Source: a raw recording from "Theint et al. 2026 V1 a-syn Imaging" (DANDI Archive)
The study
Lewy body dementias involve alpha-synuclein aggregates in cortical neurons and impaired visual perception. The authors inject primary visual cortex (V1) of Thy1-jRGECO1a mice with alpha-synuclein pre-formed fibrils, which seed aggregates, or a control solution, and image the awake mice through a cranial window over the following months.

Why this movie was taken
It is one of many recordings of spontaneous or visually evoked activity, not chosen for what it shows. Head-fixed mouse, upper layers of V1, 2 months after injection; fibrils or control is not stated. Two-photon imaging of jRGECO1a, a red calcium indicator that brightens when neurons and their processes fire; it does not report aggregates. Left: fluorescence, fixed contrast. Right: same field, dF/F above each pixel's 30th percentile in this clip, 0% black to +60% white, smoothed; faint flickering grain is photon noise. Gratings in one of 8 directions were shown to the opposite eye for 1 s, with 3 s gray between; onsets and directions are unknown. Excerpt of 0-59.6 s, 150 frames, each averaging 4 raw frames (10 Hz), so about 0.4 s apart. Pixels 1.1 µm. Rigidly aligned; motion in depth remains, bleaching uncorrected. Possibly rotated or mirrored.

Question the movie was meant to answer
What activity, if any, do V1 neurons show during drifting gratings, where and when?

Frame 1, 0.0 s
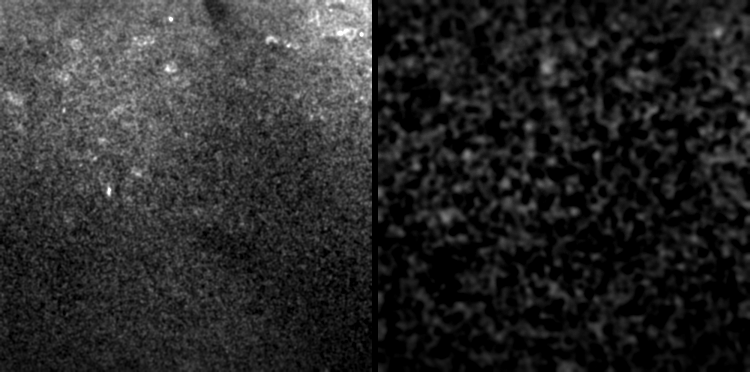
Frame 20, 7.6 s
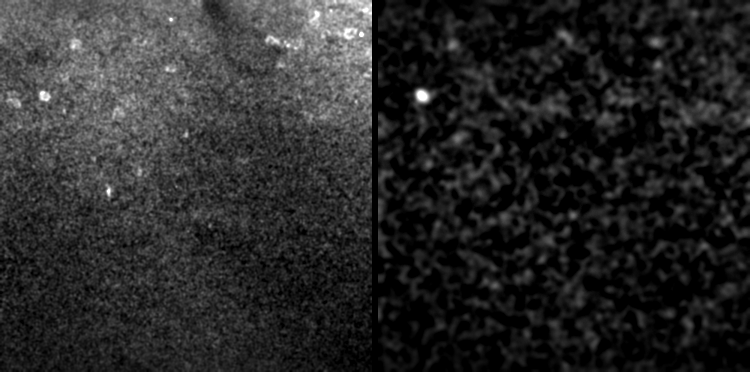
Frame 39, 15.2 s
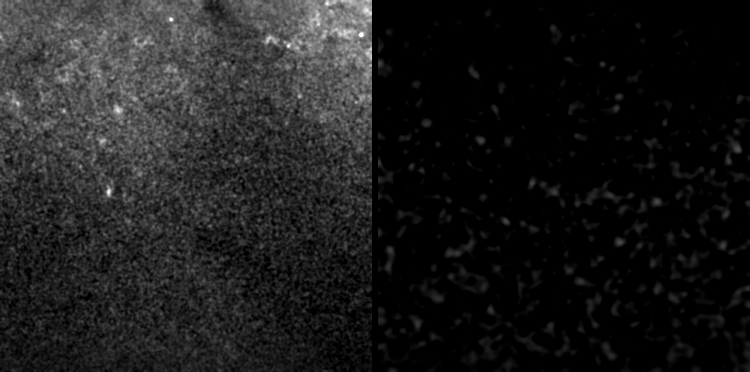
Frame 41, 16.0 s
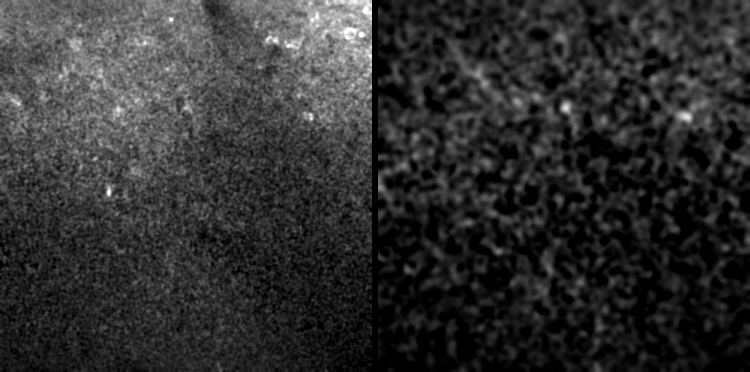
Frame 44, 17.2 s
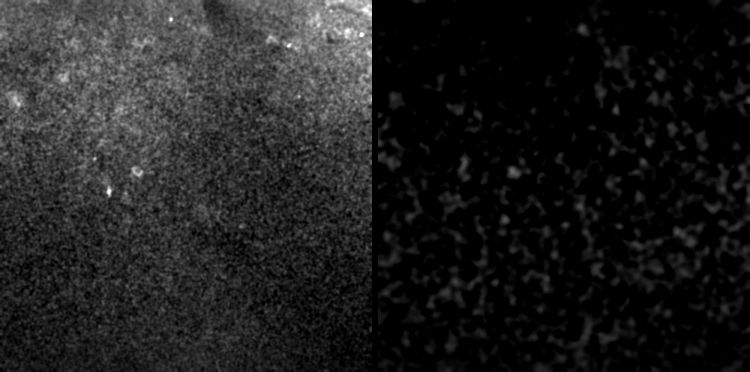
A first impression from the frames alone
Bursts early in the 4 s cycle tend to return 32 s later; bursts in the rest of the cycle mostly do not. Sorting the noted events by phase (time modulo 4 s) splits them in a way the notes do not state. Events at about 0.4 to 1.2 s phase have partners 32 s later in some of the same cells: 0.8 and 32.8 s, 16.8 and 48.8 s, 20.4 and 52.4 s, 24.8 and 56.8 s, and weakly 5.2 and 37.2 s. Strong events at other phases have no evident partner in the same cells: the two rings at 2.0 s against 34.0 s, the edge-side neuron at 6.8 to 7.6 s against 39 s, the volley at 10.0 s against 42.0 s, and the strong upper soma at 18.8 s against 50.8 s. A natural reading is that the early window is the grating response, with directions in a repeated order, and the rest is gray-period activity unrelated to direction. This would give the missing onset phase and separate evoked from ongoing firing. The sorting was done after seeing the data, and the edge-side neuron's bursts at 36.4 and 40.4 s are partial exceptions.

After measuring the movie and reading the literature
Only part of each cycle repeats 32 s later
In one mouse's visual cortex, about half of the strong cell firings in a 1.2 s stretch of each 4 s stimulus cycle (9 of 17) returned in the same cell 32 s, or eight stimuli, later, while firings at other times hardly did (4 of 35), as expected if gratings were shown in a repeating order; the stimulus log that would prove it is missing.

Neurons in primary visual cortex respond repeatably to gratings of their preferred direction, and also fire for other reasons. The first reader proposed separating the two by asking which firing returns after eight 4 s cycles. The needed proof, a stimulus log and the full recording, is not available, so the link to the gratings is inferred. The pattern itself is there.

Among 103 cell-sized regions, the population pattern best resembles itself at a delay of 32.0 s, out of all delays between 6 and 40 s. The resemblance sits in frames beginning 0.8 to 1.6 s into the cycle (r 0.32, 0.25, 0.21) and is near zero elsewhere. A scan over all windows, correcting for choosing one after looking, gives p=0.001. In the window, 9 of 17 strong single-cell events recur in the same cell 32 s later and 7 of 7 cycle pairs match; outside, 4 of 35 events do, near chance. Choosing cells from either half of the clip alone gives the same result.

Several measurements limit this. The window is later than stated. The 20.4/52.4 s pair is not a population match, two other in-window times match poorly, and two off-window times match moderately. Half-size repeats would have been missed in the last 0.8 s of the cycle. Spots without cells keep a weak echo, and whole-field brightness has a modest 4 s rhythm, though neither explains different cells returning in different cycles.

Of three grating movies from other mice, 32 s is the best delay in two; the third is doubtful, with single-cell recurrence of 10 of 62 inside and 25 of 185 outside its window. Neither of two spontaneous movies from this mouse shows the effect. As these had the same frame averaging and excerpting, and no frames are duplicated, processing did not produce it. Some repetition outside the window remains in two of the other mice, so 'the rest is unrelated to direction' holds only for this movie and within the power stated. I could not establish a stimulus phase shared across mice: one window borrowed from the others works here, and the other does not.

The best account is ordinary: direction-tuned responses to gratings shown in a repeating order, mixed with ongoing firing. Tuned, repeatable grating responses in Thy1-jRGECO1a visual cortex are published. The source paper could not be opened, and its record gives the protocol but not order or onset. What remains is practical: a probable response window and repeat length for unlogged movies. Exact onset, direction order and any relation to fibrils remain unknown.

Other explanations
(a) Chance or post hoc sorting: scan-corrected p=0.001, ROIs from one half only, two further movies; <1%.
(b) Processing: projection is none (single plane); 4-frame averaging divides 4 s exactly into 10 bins and blurs timing, the 59.6 s excerpt permits only 7 cycle pairs, and the 30th-percentile baseline and alignment apply to all movies alike. Identically processed spontaneous movies show nothing and no frames are duplicated, so averaging or excerpting does not create the repeat; <1%.
(c) Brightness, light leak, motion or focus: the field has a modest 4 s brightness rhythm, so this cannot be dismissed as absent, but it is subtracted, is not specific to 32 s (0.33 at 4 s, 0.26 at 32 s), and cannot select different somata in different cycles; shifts do not repeat at 32 s; ~2%. Neuropil contributes a little (non-cell spots 0.064 vs cells 0.26).
(d) Off-window firing also stimulus-driven (late, off or unreliable): half-size repeats would show at 2.0-3.2 s but not reliably later; ~25% for some contribution.
(e) A single dominant event or cell: rejected by 7 of 7 pairs and cell removal.
(f) Random order matching by accident: 7 of 7 pairs at exactly eight cycles; <2%.

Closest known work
Nearest, opened: PMC6181368: Thy1-jRGECO1a mice, V1 layer 2/3, 8 drifting directions, tuned responses repeated over 5 trials, half-decay 110-180 ms. Same indicator line, area and repeatability; differs in anesthesia and known stimulus timing. What is left as new is only the recovery of a probable response window and repeat length for unlogged archive movies.
PMC6448874 (opened): 8-direction gratings with gray intervals, V1 two-photon, random order in each repetition, known timing.
PMC8643497 (opened): fibril-seeded mice, somatosensory cortex, spontaneous and whisking activity, no gratings.
PMC6136155 (abstract only): correlation of responses to two stimulus repeats as a benchmark without ground truth, the same logic.
PMC4040453 (abstract only): response reliability in mouse V1 populations.
PMC13648356 (abstract only): stimulus-driven and non-stimulus-driven V1 activity in single trials.

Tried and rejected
Direction order from 8x8 similarity between cycle positions: too few repeats; circular alignment across mice inconclusive. Lag peaks at 12 and 20 s here and in other5 against 16 s in other3: no order claimed. A phase shared by all four mice: mixed out-of-sample, withdrawn as a finding. Event counts by phase alone: 62 of 148 onsets fall in the three window bins (30% of time), only a modest excess. Volley at 48.8-52.4 s or a few cells as the cause; duplicated frames; half-clip ROI bias: rejected.

